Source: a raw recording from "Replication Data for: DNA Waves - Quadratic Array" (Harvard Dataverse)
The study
Cell-free polymer physics, with no cells or enzymes. Solutions of purified, stained DNA are pushed by pressure through a microfluidic channel holding a square array of fixed micropillars. DNA length (1 to about 166 kbp), concentration, buffer and pressure vary between recordings, so that flow can be compared across conditions.

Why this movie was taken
It is one of a pressure series (50 to 2000 mbar) with 1 kbp DNA, the shortest length in the collection, at 422 ng/uL in 5x TE with beta-mercaptoethanol (inferred 3%). Nominal pressure is 1000 mbar; when it was switched on or off is unknown. Single-channel widefield fluorescence, 10x, mid-array (from the file name). Grey is DNA-bound dye (YOYO-1 per the paper); brightness roughly follows local DNA amount and illumination. Pillars (about 18 µm pitch) and walls are dark. About 1.60 µm/pixel (inferred). 225 consecutive raw frames, 21.0 ms apart, 19 ms exposure, 13.24 to 17.96 s of a 31 s recording. Contrast is fixed within this movie and not comparable with others. Single molecules are not resolved, flow direction is not recorded, and fluid can pass several pillars between frames. The excerpt was not chosen for its content and may be uneventful.

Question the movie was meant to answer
At this DNA length, concentration and pressure, is the fluorescence between the pillars uniform and steady, or does it vary in space or time?

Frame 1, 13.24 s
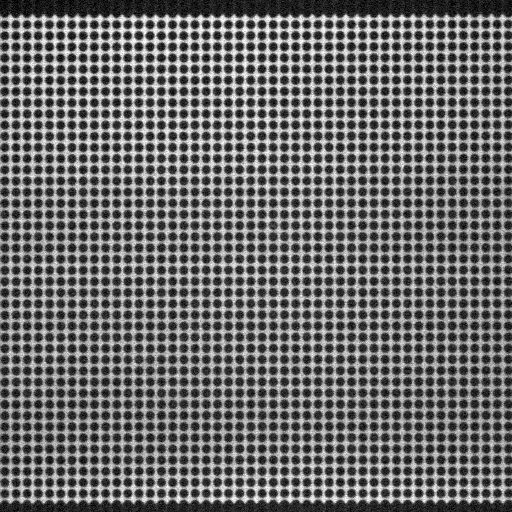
The system is a solution of short DNA with no cells or enzymes, pushed through a square array of fixed pillars between two side walls. Each 1 kbp duplex is only about 0.3 to 0.4 µm long, several persistence lengths, and coils to roughly a tenth of a micrometre, far smaller than the gaps. By my estimate, 422 ng/µL is somewhat below the concentration where such coils overlap, so they entangle little, and each should relax within about a millisecond. In a similar square array, 48.5 kbp lambda DNA at about four times its overlap concentration breaks into device-wide waves at high flow velocity (PMC10893274); the experiment asks whether the shortest DNA does this at 1000 mbar.

At this moment DNA occupies every visible gap, but it is not equally dense across the channel. Measured against the same field at 50 mbar, it lies in lanes parallel to the side walls: the gaps nearest the walls are a fifth or more brighter than typical, the third of the channel beside one wall is denser than the rest, and the thinnest lane, near the middle, is about 7% below average. Each lane keeps its level along the roughly 0.75 mm compared, which is how DNA carried along parallel streamlines would look. Illumination is an unlikely cause, because the shading along the channel is the same at both pressures. One frame does not show motion; lanes left by earlier flow would look the same.

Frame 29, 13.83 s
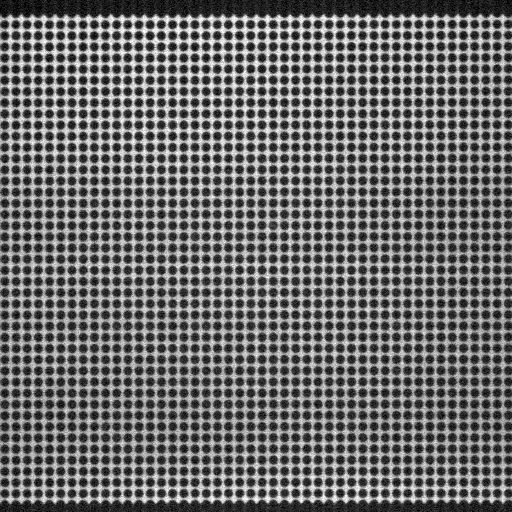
The DNA lanes keep their places and contrast over these 0.6 s, with no wave or depleted patch forming or travelling along them. The only change is a faint loss of stain, about half a percent through most of the channel and less beside the denser wall.

If the pressure is driving flow, the DNA in each gap has probably been replaced many times, with each lane fed by its own stream of slightly denser or thinner solution from upstream. Coils that cross one pillar spacing in several milliseconds, as a guess, can relax between pillars, store little elastic stress and stay on their streamlines. Lanes held so steadily fit orderly laminar flow, although a stationary solution would also keep them this long, and fluctuations shorter than the 19 ms exposure would be averaged away.

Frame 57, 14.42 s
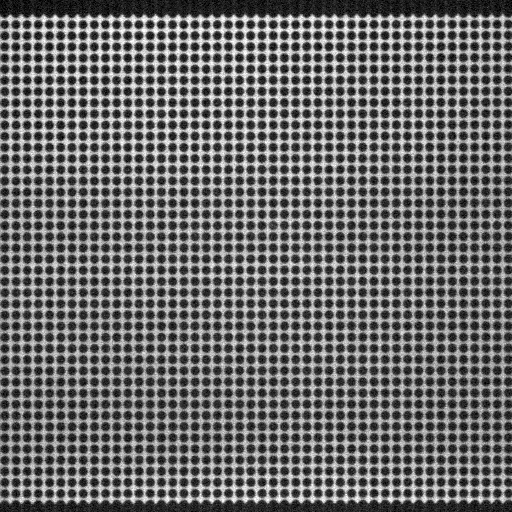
The DNA lanes again hold still, and over these 0.6 s no patch of denser or thinner solution forms, passes or fades along them. The slow, travelling concentration waves known from long, concentrated DNA would probably have shown up within these 1.2 s at similar contrast, so the pattern here looks like a different thing: standing lanes along the channel, probably inherited from unevenly loaded solution upstream, rather than waves made by elastic stress in the array.

One pillar near the middle of the array is slightly less dark than its neighbours and stays that way. The same pillar shows the same excess signal in the companion recordings from 50 to 2000 mbar, so it is a fixed feature, probably a pillar defect or long-lasting adsorbed DNA, and nothing this flow is building up.

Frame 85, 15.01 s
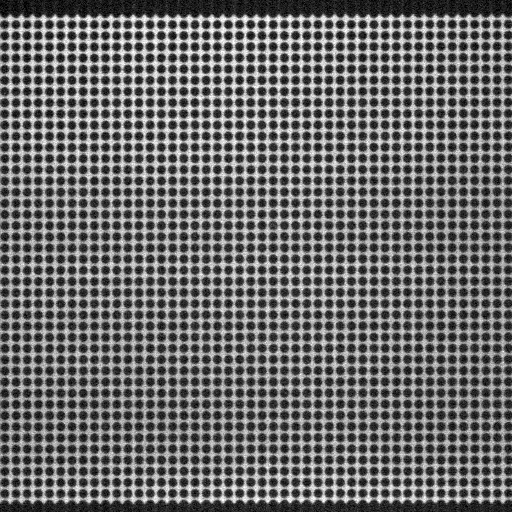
The DNA solution is dimming very slowly, by a little under 1% since the start through most of the channel, while the lane beside the denser wall has lost only about 0.2%. The lanes otherwise keep their order, and no wave, wake or depleted patch appears even briefly.

The uneven loss is informative. Lamp drift should dim every lane by the same fraction, and bleaching should be strongest when the molecules stay longest in the light, yet the companion recordings at 50 and 200 mbar hold their brightness much better. The more likely cause is that the streams feeding most lanes are arriving slightly thinner in stained DNA, which modestly favours moving solution over still. No bright rims have built up around the pillars, so any adsorption or trapping of DNA there is too slow or too weak to see.

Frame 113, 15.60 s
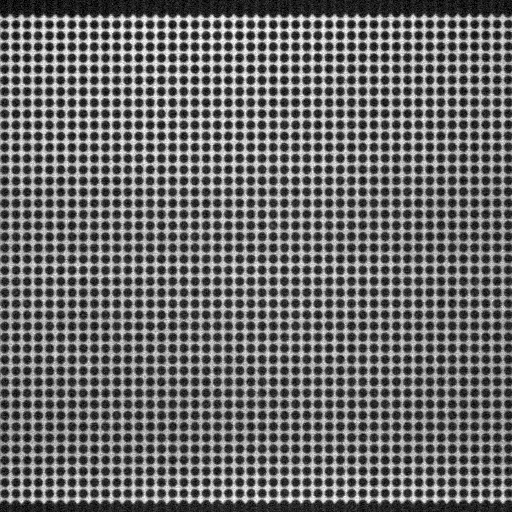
The DNA lanes persist unchanged in place, with the stain outside the denser wall lane now about 1.3% below its starting level, and no band or patch travels along them.

Slow diffusion explains why the lanes survive. A free 1 kbp duplex diffuses at several square micrometres per second in dilute solution, so in 2.4 s it wanders only about 5 µm, less than one pillar spacing. Blurring a lane edge some 20 µm wide would take roughly a minute by my estimate. Neighbouring streams of different DNA content can therefore run side by side through the field with little mixing, provided nothing stirs them. That the edges stay put argues that the short coils are not stirring the flow, as expected if they store little elastic stress; it does not by itself show how fast the solution moves.

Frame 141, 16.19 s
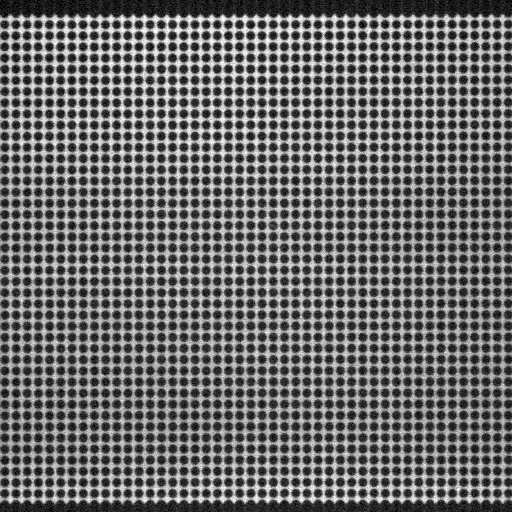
The DNA lanes again keep their positions over these 0.6 s, and the slow, uneven dimming continues to about 1.6% outside the denser wall lane. No band or depleted patch forms or drifts along the channel.

This result has a limit: the dye reports how much DNA is present, not how fast it moves or how far each coil is stretched. If the solution is flowing, these short molecules could be briefly aligned or extended as they squeeze between pillars, and speed along a lane could fluctuate, without altering the stain, because each lane is uniform along its length. Sideways swings of the flow are different: they would carry denser solution into thinner lanes and wobble the lane edges, and none is seen. Rapid relaxation of 1 kbp coils remains the likeliest reason, if the pressure is on, that the streams stay straight.

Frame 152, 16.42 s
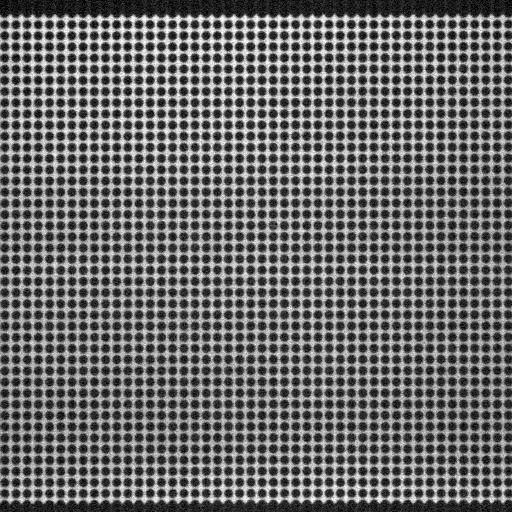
The DNA solution shows no visible change over this shorter interval of about 0.2 s: the lanes along the channel stay in place, and frame-to-frame differences are grain and a slight flicker of the whole field.

The close spacing of these moments tests for faster events. If the coils cross a pillar spacing in about 5 ms, as guessed earlier, fluid would traverse the roughly 0.8 mm length of array in view in about 0.2 s. A dense or depleted patch carried at that speed should then appear at several successive positions, though blurred over a few pillars by the exposure. None does, so broad, fast-carried DNA patches are unlikely here as well as slow waves. Faint or pillar-sized ones could still be missed. The variation is therefore across the streams and not along them.

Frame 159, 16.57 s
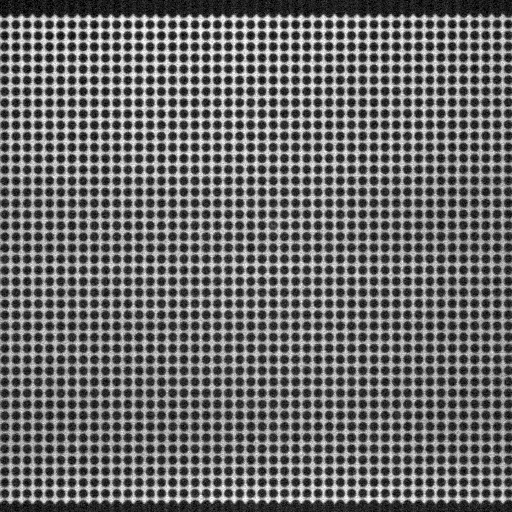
The DNA solution did not visibly change over this 0.15 s: the lanes stay fixed, and smaller differences neither persist nor travel from one frame to the next.

The slightly less dark pillar near the middle offers a small local check. If it carried adsorbed DNA that was collecting more molecules, or if it disturbed the flow enough to shift the short coils, the solution beside it might become denser or thinner on one side. Its neighbouring gaps match others in the same rows to within a few percent, so it has no detectable effect on the DNA around it, nor does a trail extend from it along its lane. That also means it gives no clue to flow direction.

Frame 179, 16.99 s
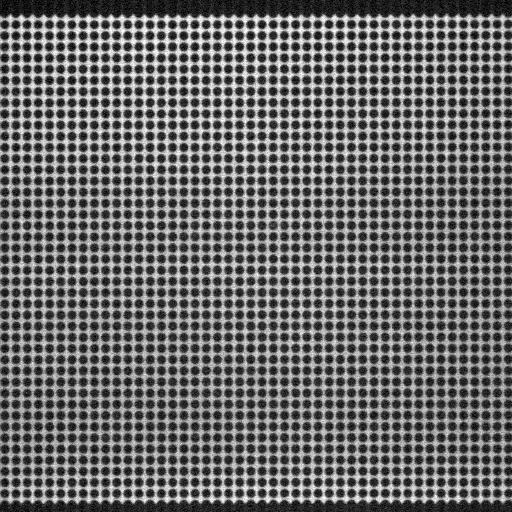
The DNA lanes stay in place over these 0.4 s, and the solution outside the denser wall lane is now about 2% dimmer than at the start. The dimmest gaps, midway between the side walls toward one end of the view, combine two things. The falloff toward the end of the view is uneven illumination, because it is the same in recordings at other pressures. The low level midway between the walls belongs mostly to the DNA, because that part changes with pressure.

Conservation of DNA helps in reading this. Flow neither makes nor destroys molecules, so if elastic stress were gathering coils into dense regions inside the array, depleted regions should deepen beside them downstream. The lanes instead have the same contrast at both ends of the view. They have probably been set upstream, where the solution entered unevenly, and are only being carried through here. This fits short coils that relax too quickly to reorganise the solution.

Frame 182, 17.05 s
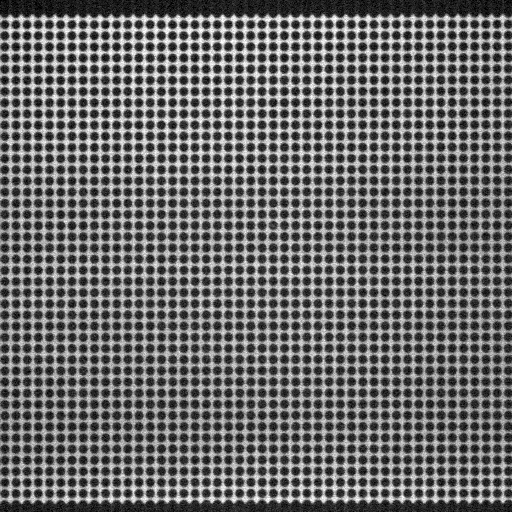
The DNA solution did not visibly change over these 0.06 s, too short for the slow dimming to show: every lane keeps its level within the grain, and no dense or thin patch shifts from one consecutive frame to the next.

A rough estimate shows why the streams might stay orderly. Related arrays have gaps of about 4 µm between pillars of 7 µm radius (PMC10893274). At the guessed crossing time of 5 ms per pillar spacing, fluid squeezing through such gaps would be sheared at a few thousand per second. A 1 kbp coil probably relaxes in a few tenths of a millisecond, so shear and relaxation would be roughly comparable, giving slight stretching rather than strong extension. That fits the absence of waves but depends on an unmeasured speed; faster flow would stretch the coils more.

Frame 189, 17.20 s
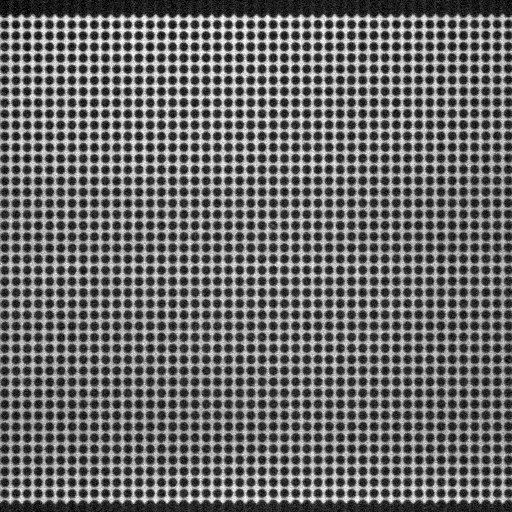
The DNA solution did not visibly change over this 0.15 s, with the lanes still fixed and no dense or thin patch moving through the area.

The pillars offer a check that exposure blur does not spoil. If DNA repeatedly piled up ahead of each pillar or thinned out behind it, that pattern would stay fixed to the pillar and survive averaging even in fast flow. Long DNA does this: with lambda DNA at high velocity, DNA-poor zones form in the gaps between pillars along the flow (PMC10893274). Here those gaps have the same level, relative to the gaps across the channel, as they do at 50 mbar, to within about 1%. The open junctions among four pillars are brighter than the narrow gaps at both pressures, so blur from the dark pillars probably explains that. Stagnant, DNA-poor wakes are therefore absent or too weak to resolve, as expected if 1 kbp coils recover quickly after each pillar.

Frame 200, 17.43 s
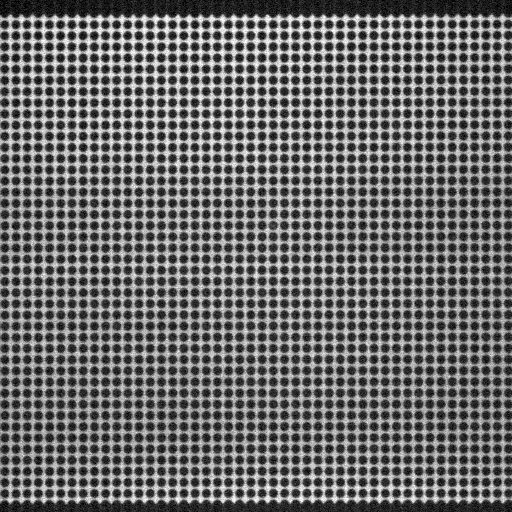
The DNA solution did not visibly change over this 0.23 s: the lanes hold, smaller brightness differences come and go between neighbouring frames, and no dense or thin patch grows or travels.

The contrast with longer DNA helps explain this. In other work, dilute 48.5 kbp lambda DNA in watery buffer takes roughly a tenth of a second to recoil, and studies of waves in similar arrays use a measured 1.43 s for their lambda solutions (PMC10893274). At the guessed few milliseconds per pillar, such a molecule would reach many pillars still stretched, so stress could add up along its path and couple to its neighbours. A 1 kbp coil, recoiling in well under a millisecond, would probably arrive at each pillar with almost no memory of the last. Streams that keep their lanes fit that loss of memory, but this does not test it, because the speed remains unmeasured.

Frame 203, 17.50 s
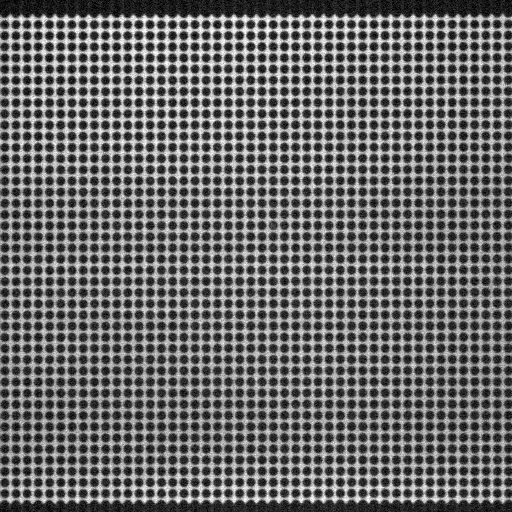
The DNA solution did not visibly change over this 0.06 s: the lanes stay as they were, remaining differences are grain, and no dense or thin patch moves through them.

Repulsion between molecules should work against the lanes. DNA is strongly negatively charged, and the EDTA in TE buffer binds the divalent ions that could help bring chains together, so crowded chains tend to spread into thinner neighbouring solution. That osmotic spreading still proceeds by diffusion, which would probably need tens of seconds or more to flatten lanes tens of micrometres wide. The driving pressure pushes water and DNA along together, so it does not separate them by itself but can carry an existing unevenness past faster than it fades. No bright clumps appear in the gaps, which fits dispersed molecules, but the stain does not test the repulsion.

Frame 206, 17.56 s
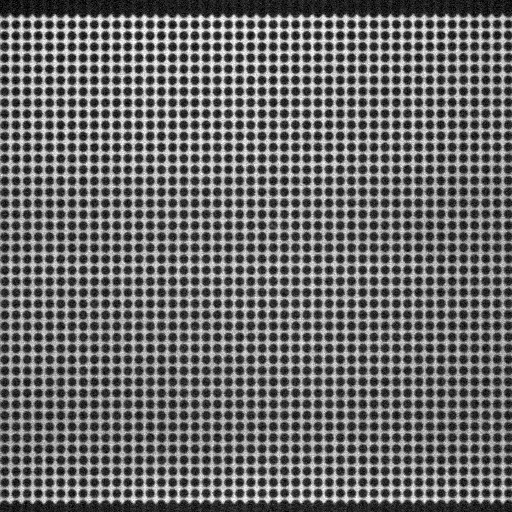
The DNA solution did not visibly change over this 0.06 s: the lanes keep their levels, including the dense one reaching in from the brighter side wall, and no smaller patch persists or travels.

The wall side offers another check. In other work, flexible polymers stretched by shear tend to drift away from walls, leaving a thinned layer. Here the gaps nearest both walls are instead a fifth or more brighter than typical gaps, measured against the same field at 50 mbar. The dense layer spans about a quarter of a millimetre at one wall but only about 50 µm at the other. Migration driven by the walls should act alike on both sides, so this lopsided enrichment more likely comes from how the solution entered. Any thinned layer around coils a tenth of a micrometre across would probably be narrower than one 1.6 µm pixel and could exist unseen.

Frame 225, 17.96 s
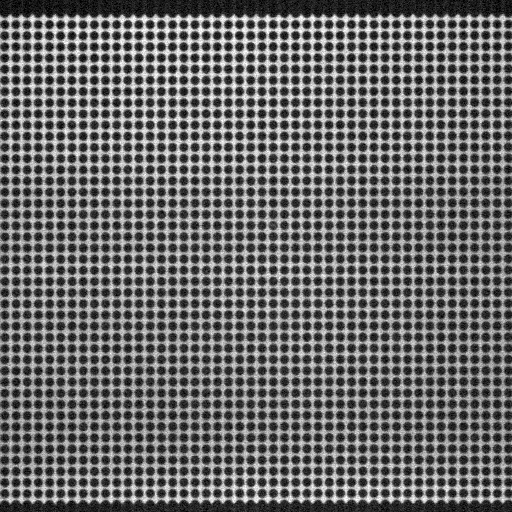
The DNA lanes stay in place through these last 0.4 s and so through the whole 4.7 s excerpt, with no wave or patch ever travelling along them. Most of the channel ends about 2 to 2.5% dimmer than it began, but the gaps beside the denser wall lose less than half a percent.

For the question asked, the DNA is nearly steady in time but not uniform in space: it varies by about a quarter across the channel and hardly at all along it. If the pressure was on, the likeliest reading is laminar flow carrying unevenly loaded streams past the pillars, with 1 kbp coils that relax too fast and entangle too little to stir them. The dependence of the lanes on pressure and their unequal dimming favour moving solution, but the stain cannot give its speed or direction. Tracer beads would show both, and longer DNA at the same concentration and pressure would test whether chain length makes the difference.

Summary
A solution of 1 kbp DNA fills a square array of fixed pillars, with no cells or enzymes acting. Flow around pillars can stretch polymers, and in similar arrays long, concentrated lambda DNA forms travelling waves at high flow velocity (PMC10893274). Coils this short, about a tenth of a micrometre across and probably below their overlap concentration, should entangle little and relax in under a millisecond, so each would lose its stretch before the next pillar unless flow is very fast.

From 13.24 to 17.96 s the DNA formed no wave, travelling patch or visible wake. It was, however, unevenly spread across the channel in lanes parallel to the walls, densest beside both walls and thinnest near the middle, and each lane was uniform along its length. Most lanes dimmed by about 2 to 2.5%, while the gaps beside the denser wall hardly dimmed. Laminar flow carrying unevenly loaded streams would look like this. The stain gives no speed or direction, and a solution left in lanes by earlier flow would keep them for these few seconds.

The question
The fluorescence between the pillars is nearly steady in time but not uniform in space. Relative to the same field at 50 mbar, it ranges from about 8% below to 19% above average across the channel, with a dense layer about a quarter of a millimetre wide at one wall and about 50 µm wide at the other. Along the channel it varies by only about 0.2%. Illumination is unlikely to explain the lanes, because the shading along the channel is the same at both pressures. The lane pattern at 13.24 s is still there at 17.96 s, and the closely spaced frames from 16.42 to 17.56 s showed no faster variation.

Travelling variation broad enough to span several pillars would have been noticed at about 0.1% of the signal, but pillar-sized or faster, blurred fluctuations could be missed. The movie does not show when flow began, and the comparison assumes that the 50 mbar recording is itself close to even. Linking the lanes to 1000 mbar therefore relies on the nominal setting and on their difference from 50 and 200 mbar.

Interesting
First, the lanes hold DNA that differs by about a quarter across the channel without mixing. They were probably set upstream by uneven loading, since their contrast is the same at both ends of the view and is lower in the 2000 mbar recording than at 1000 mbar; confidence in the lanes is high, in their origin moderate. Imaging the inlet, or repeating with a well-mixed reservoir or free dye, would test this.

Second, the dimming differs between lanes and is much weaker at 50 and 200 mbar, which argues against lamp drift or bleaching alone. A slowly thinning supply of stained DNA is my best guess, with moderate confidence; a longer recording with a reference dye would separate these.

Third, one pillar near the middle of the array stays less dark than its neighbours, and does so at every pressure examined. It is a fixed feature, probably a defect or long-lasting adsorbed DNA; imaging it before DNA loading and after a DNase rinse would distinguish these. The other pillars build no visible bright rim, though blur hides thin layers.

